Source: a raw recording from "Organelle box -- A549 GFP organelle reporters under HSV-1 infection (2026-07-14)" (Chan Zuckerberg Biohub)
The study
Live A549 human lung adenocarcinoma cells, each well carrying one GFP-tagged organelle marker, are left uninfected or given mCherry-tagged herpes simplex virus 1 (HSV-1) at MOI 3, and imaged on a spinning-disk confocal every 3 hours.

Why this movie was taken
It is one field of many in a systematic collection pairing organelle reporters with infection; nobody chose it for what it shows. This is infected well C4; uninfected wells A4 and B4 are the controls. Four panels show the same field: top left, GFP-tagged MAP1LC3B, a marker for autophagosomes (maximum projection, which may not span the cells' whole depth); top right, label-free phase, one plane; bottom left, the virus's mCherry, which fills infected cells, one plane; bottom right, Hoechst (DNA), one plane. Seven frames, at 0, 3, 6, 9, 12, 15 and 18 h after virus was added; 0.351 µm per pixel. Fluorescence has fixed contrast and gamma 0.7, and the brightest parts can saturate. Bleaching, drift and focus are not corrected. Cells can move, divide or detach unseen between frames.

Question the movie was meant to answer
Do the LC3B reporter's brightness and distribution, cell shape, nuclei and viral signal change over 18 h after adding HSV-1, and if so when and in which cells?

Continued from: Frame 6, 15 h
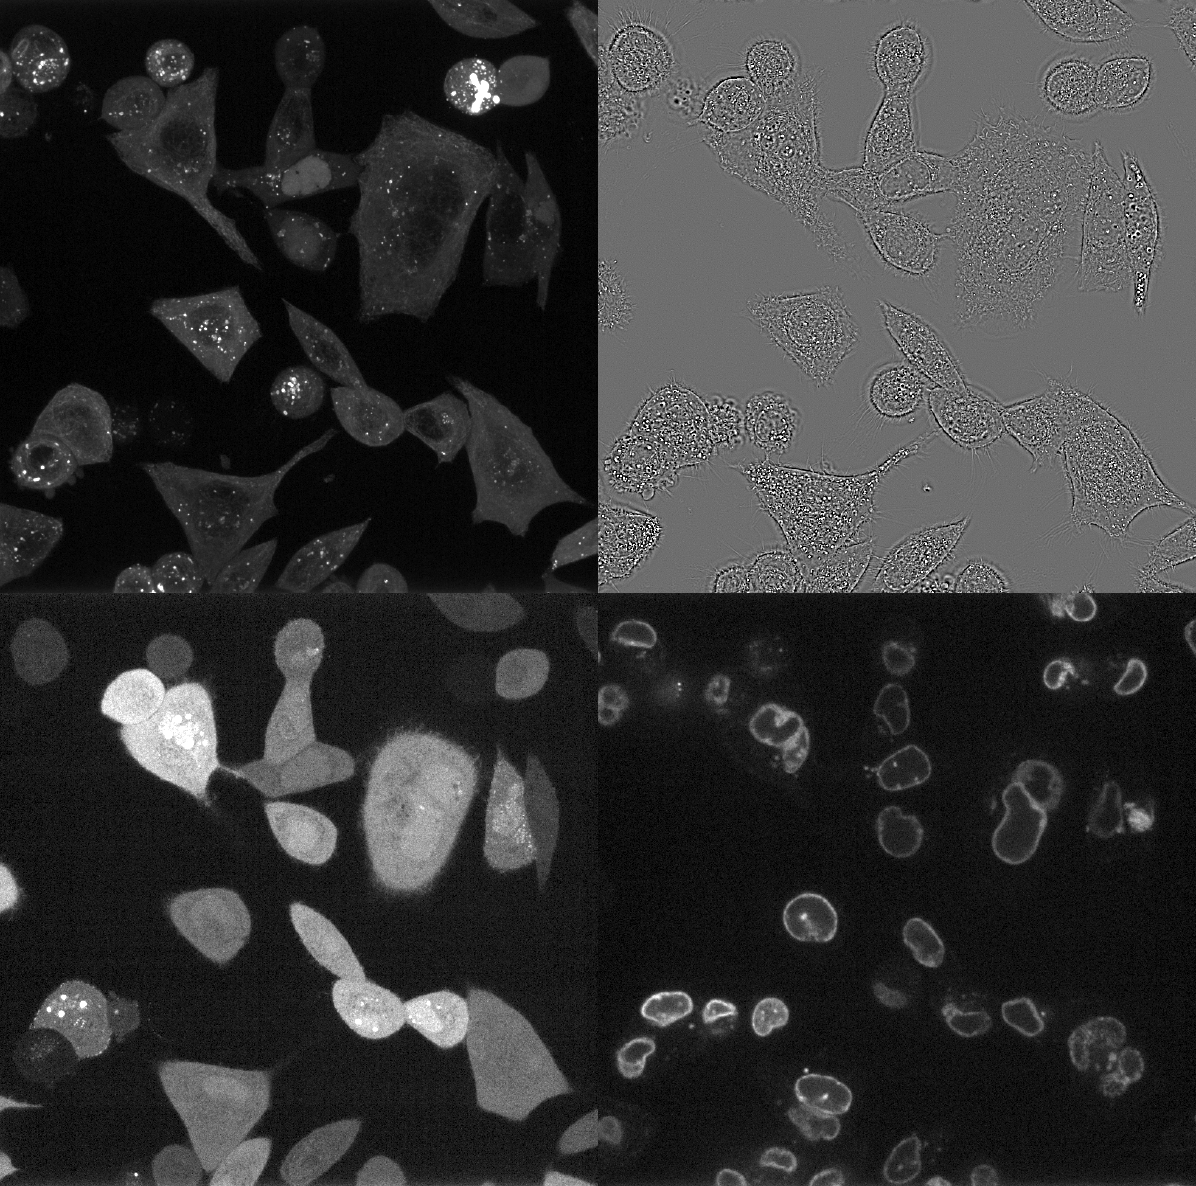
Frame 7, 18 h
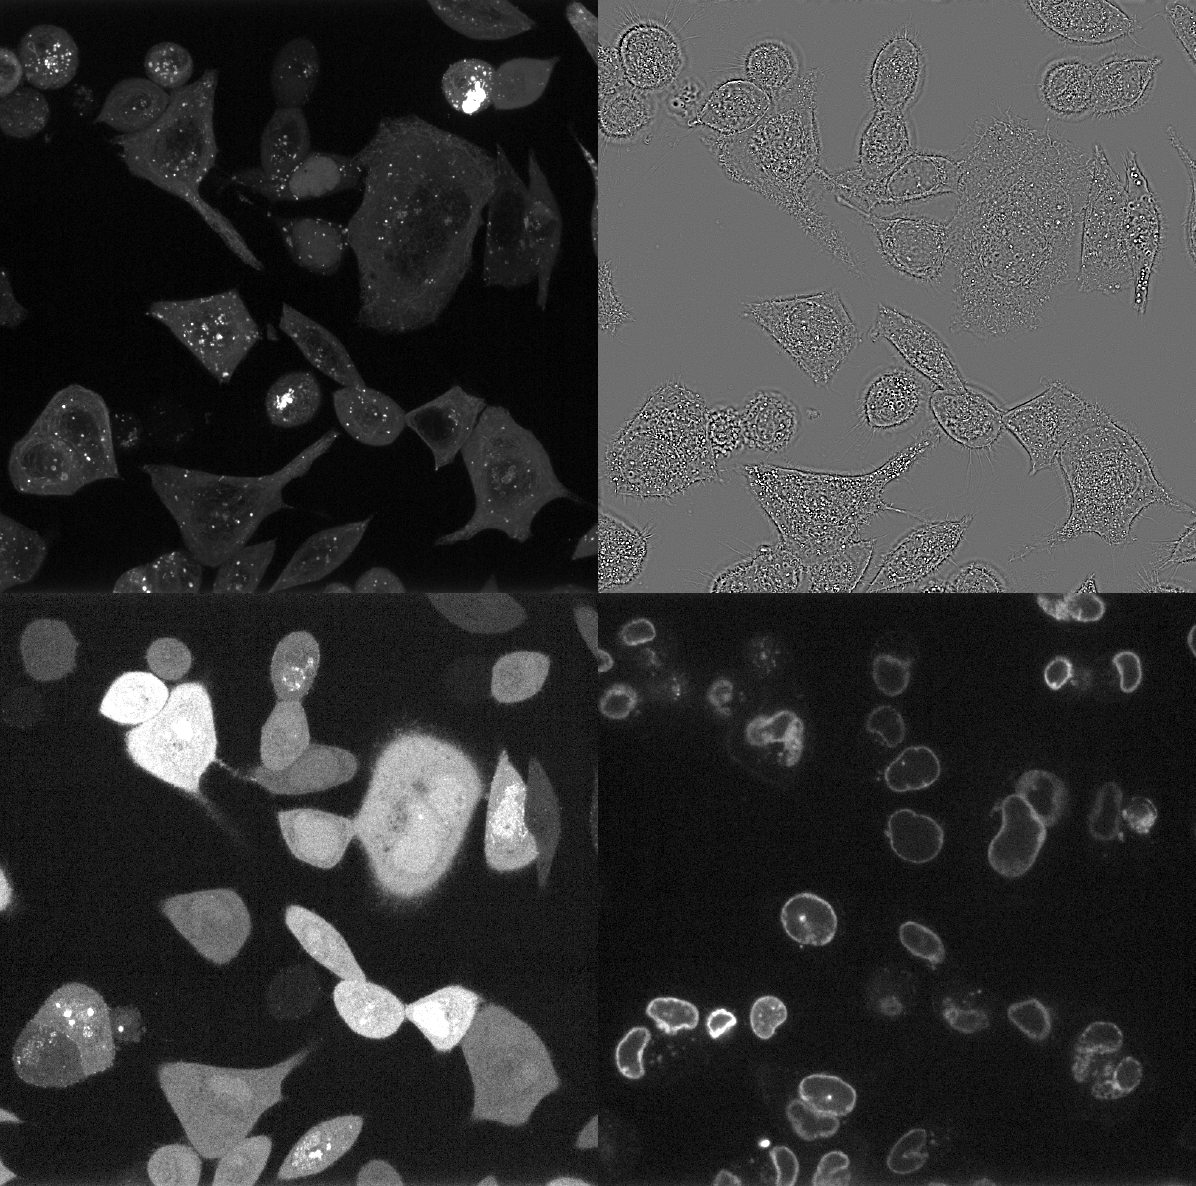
Infection is still spreading through late starters while several of the earliest cells have reached a plateau, changing little since 15 h. The brightest pair instead keeps rising until the signal saturates. Their focal contrast fades as the surrounding signal rises, whereas a compact cell in the lower chain now has mCherry concentrated across its nucleus. New nuclear specks form in the upper spindle cell and in a bottom-edge spindle cell, so each cell seems to follow its own viral clock.

The round cell with rising LC3B puncta now turns faintly mCherry-positive as the puncta gather into one clump. At 15 h I treated it as accumulating without detectable expression, but it may already have been in early infection. In the brightest LC3B cell mCherry stays faint and almost flat, as it has since 9 h.

Nuclear-enriched LC3B persists in the horizontal cell, making a transient fluctuation unlikely. Hollow nuclei have also swollen: in the cell below it, nuclear area in this plane has grown from about 145 µm² at 6 h to about 330 µm², as expanding replication compartments would require. The two lower-left cells flatten together yet keep a sharp mCherry boundary, so contact alone does not mean fusion. Most infected cells remain attached, so despite hollowed, swollen nuclei, widespread lysis has not occurred by 18 h.

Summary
Autophagosomes form as cytosolic LC3B-I is lipidated and disappear by fusing with lysosomes, so puncta show the balance of the two. HSV-1 takes over the nucleus and, in other work, can block autophagy through ICP34.5, with effects that depend on cell type (PMC9655901). At 0 h the A549 cells were spread, mCherry-negative and already held scattered autophagosomes. Several rounded by 3 h and more by 6 h; some partly re-spread by 9 h, but cell cover still fell from about 60% of the field to about a third by 18 h. Viral mCherry became visible at 6 h in about ten cells, rose sharply by 9 h and reached most cells by 15–18 h, when several early cells had levelled off and late starters were still joining. From 6 h chromatin retreated to the rim of nuclei that later swelled, probably around replication compartments, and some nuclei gained changing mCherry foci. Between 3 and 9 h infected cells apparently fused with neighbours in about three places. LC3B split: many strongly infected cells ended dimmer with fewer puncta, while others, mostly rounded, gathered puncta into clumps, and one showed clearly nuclear-enriched LC3B from 15 h. Most infected cells were still attached at 18 h.

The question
The movie largely answers for virus, nuclei and shape. Viral signal changes first at 6 h and strongly at 9–18 h, asynchronously between cells. Nuclei hollow from 6 h in most positive cells and widely by 12–15 h. Cells retract from 3 h, before visible mCherry. In three uninfected fields from wells A4 and B4, cells instead spread and kept dividing, nuclei did not hollow and mCherry stayed absent, while two other infected fields resembled this one. These changes therefore go with virus exposure. LC3B has no such clear answer. Puncta fall in several strongly positive cells from 9 h but persist or clump in others. Puncta per cell area also fall early in an uninfected field, and median reporter brightness drops about 55% here, 30–45% in the other infected fields and 8–25% in uninfected ones, so part of the dimming is probably not viral. Rounding in projection, bleaching and steady-state puncta prevent a reading of flux.

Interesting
1. Infection may pass by cell fusion. The lower large cell, mCherry-negative at 6 h, is evenly positive at 9 h with a second, hollow nucleus, just as an infected spindle cell disappears; the central cell and, earlier, the disc also merge with neighbours. HSV-1's gB, gD and gH/gL can fuse cells (PMC8472851). Moderately sure, since overlap or engulfment could look similar between three-hour frames; test with minute-scale stacks, mixed cells carrying two cytosolic dyes, and fusion-blocking antibody.

2. LC3B becomes nuclear-enriched in the horizontal cell at 15–18 h, more weakly in the cell below, while cytoplasmic signal and puncta fall. LC3B-I may be retained in the nucleus, making it unavailable for autophagosomes. The enrichment is fairly sure, its meaning is not: a few uninfected cells have nuclear-bright reporter, and a study of infected human glial cells found no nuclear GFP-LC3B puncta and no LC3B in nuclear fractions (PMC12294389). Test with confocal stacks, a lipidation-deficient LC3B (G120A), a GFP-only control and photobleaching.

3. The two cells with the heaviest LC3B clumps express mCherry weakly: the brightest cell stays faint and nearly flat from 9 h, and the central round cell turns positive only at 18 h. Autophagy might restrict virus, or blocked clearance might mark stressed cells. Low confidence: other late cells have dim LC3B, and the round cell's nucleus lies partly out of focus. Test by tracking many cells, with ATG5 knockout, bafilomycin and a tandem mCherry-free flux reporter.

